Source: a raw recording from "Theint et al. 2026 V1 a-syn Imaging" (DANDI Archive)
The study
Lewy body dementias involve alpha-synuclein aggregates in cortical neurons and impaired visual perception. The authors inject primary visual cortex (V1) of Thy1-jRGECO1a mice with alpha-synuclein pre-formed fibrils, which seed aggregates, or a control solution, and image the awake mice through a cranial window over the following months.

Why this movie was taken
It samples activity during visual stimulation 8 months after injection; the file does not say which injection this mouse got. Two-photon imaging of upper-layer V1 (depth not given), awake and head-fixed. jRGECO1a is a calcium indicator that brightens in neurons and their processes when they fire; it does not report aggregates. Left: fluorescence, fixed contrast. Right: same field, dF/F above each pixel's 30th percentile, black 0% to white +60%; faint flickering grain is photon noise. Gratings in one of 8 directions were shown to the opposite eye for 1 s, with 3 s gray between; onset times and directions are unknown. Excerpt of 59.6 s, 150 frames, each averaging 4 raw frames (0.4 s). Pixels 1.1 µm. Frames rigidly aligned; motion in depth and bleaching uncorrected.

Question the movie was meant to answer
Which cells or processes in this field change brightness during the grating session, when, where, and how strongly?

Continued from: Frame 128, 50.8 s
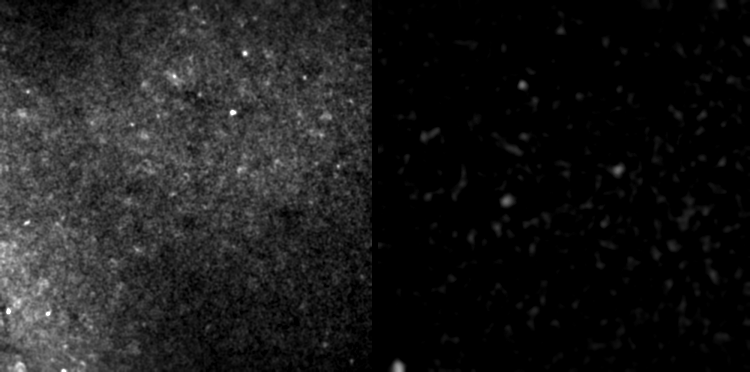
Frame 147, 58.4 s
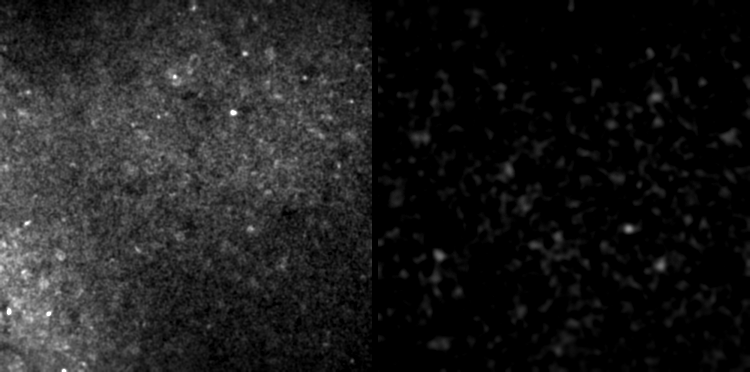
The neuron at the upper right corner probably fires strongly around 57 s. It is as bright as the steady points, near +100% dF/F at 56.8 and 57.2 s, while neuropil around it is quiet and mainly the left half of the tissue is raised. This favours local spiking. It lies where the corner ring fired at 24.8 and 32.4-33.2 s, whereas the ring of 10.4 s was another cell. It drops to about a third at 57.6 s, which fits calcium clearance, is raised a little again at 58.0 s and is gone by 58.4 s.

The neuropil rises modestly to 53.6 s, falls at 54.4 s and lifts again at 54.8 and 56.0 s, always by less than 6%. A small probable soma below and left of centre and a spot at the lower edge accompany both the 53.2 and 56.0 s lifts but are weak between them, probably firing twice. The strongest shared event comes last: the neuropil gains about 7% across the field at 58.0 s and is back at rest one frame later. A soma beside the brightest neuropil flares over 57.6-58.0 s, starting before it.

At 58.4 s, as activity subsides, a ring appears beside the upper bright points with almost no dF/F, probably a resting soma. The weak rises near 54 s and the sharper one at 58 s fall on the 4 s series.

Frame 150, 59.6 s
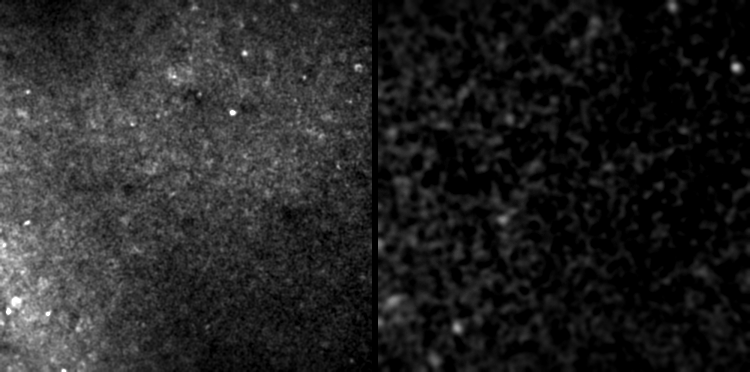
V1 ends the excerpt with a weak neuropil rise, mostly in the left half, while two probable neurons brighten separately from it. dF/F is nearly empty at 58.4 s, lifts at 58.8 s, spreads most on the left by 59.2 s, and is subsiding by 59.6 s. This is far smaller than the main field-wide rises, and the recording stops before the next position of the 4 s series.

The ring near the upper right corner reappears at 59.2 s and is stronger at 59.6 s, although the neuropil around it stays quiet. It sits at the place of the cell seen at 57.2 s and earlier, so renewed spiking of one repeatedly active neuron is the simplest explanation. A soma in the brightest neuropil likewise brightens by 59.6 s as the shared signal falls, probably by firing. The resting ring beside the upper bright points loses its outline by 59.2 s while the bright points hold, so a small depth motion may contribute.

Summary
Upper-layer V1 neurons admit calcium when they spike; jRGECO1a brightens, then loses half its signal within about 0.11-0.18 s in these mice (PMC6181368). Over this minute the tissue alternated between near-rest and brief field-wide neuropil rises of about 5-21%, with scattered probable somata or processes brightening at their own times. A 4 s rhythm runs through the record: rises fall near 2, 6, 10, 14, 22, 26, 30, 34, 42, 46, 50 and 58 s, weakly near 38 and 54 s, and not at 18 s. Others, near 4, 16.8 and 40.4 s, are off that cycle. Individual candidates included a cell right of centre (10.4, 14.0 s), a different one beside it (6.4, 10.0, 42.0 s), one just below centre (14.4, 26.4, 34.8, 46.0 s) and a ring near the upper right corner (24.8, 32.4, 40.4, 57.2, 59.6 s). Collapses within 0.4 s fit calcium clearance and need no shift in focus. The brain did move in depth near 10, 17, 26 and 42-43 s, with a one-frame jolt at 28 s. Those shifts outlast the rises, so they can reveal or hide single cells but do not explain the field-wide waves.

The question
The movie answers most of this. Neuropil across the whole field rises, most at 10.0 s (+21%), in proportion to its resting brightness rather than as a uniform glow, which argues against stray screen light. Single cells go past the display ceiling: the corner ring reached about +105% and a cell near the right edge about +118%. Gratings probably drive much of this. The field-wide signal is locked to the 4 s stimulus period far beyond chance, and so are 11 of 56 repeatedly active sites. A 4-month grating movie of this mouse shows the same, while its 8-month movie in front of a black screen shows no significant field-wide locking and none of 54 sites. Onset times and directions are still unknown, so tuning and latency cannot be judged, and neither treatment nor aggregate effects can be.

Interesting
1. The cell below centre is locked to the 4 s cycle but active in only about nine of fifteen cycles, and several times it peaks 0.4-0.8 s after the neuropil (14.4, 26.4, 34.8, 46.0 s). It may prefer some directions and fire late or long, perhaps as an offset response. Confidence in the locking is high, in the cause low. Stimulus logs would give its tuning and latency.

2. The brightest compact points mostly held through lulls and rises. They could be lysosomal indicator, known in these lines (PMC6181368), autofluorescent lipofuscin or static processes. I am fairly confident they are mostly not activity, but unsure of their identity. Emission spectra, unlabelled age-matched mice and LAMP1 staining would help; phospho-synuclein staining would test any link to aggregates.

3. Depth shifts coincided with several of the largest rises (10, 16.8, 26 and 42.4 s), and the focal plane then relaxed over many seconds. Running or startle could both move the brain and raise activity across V1. The coincidence is clear in this minute, its cause is not. Running and pupil records and a calcium-independent label would test it.

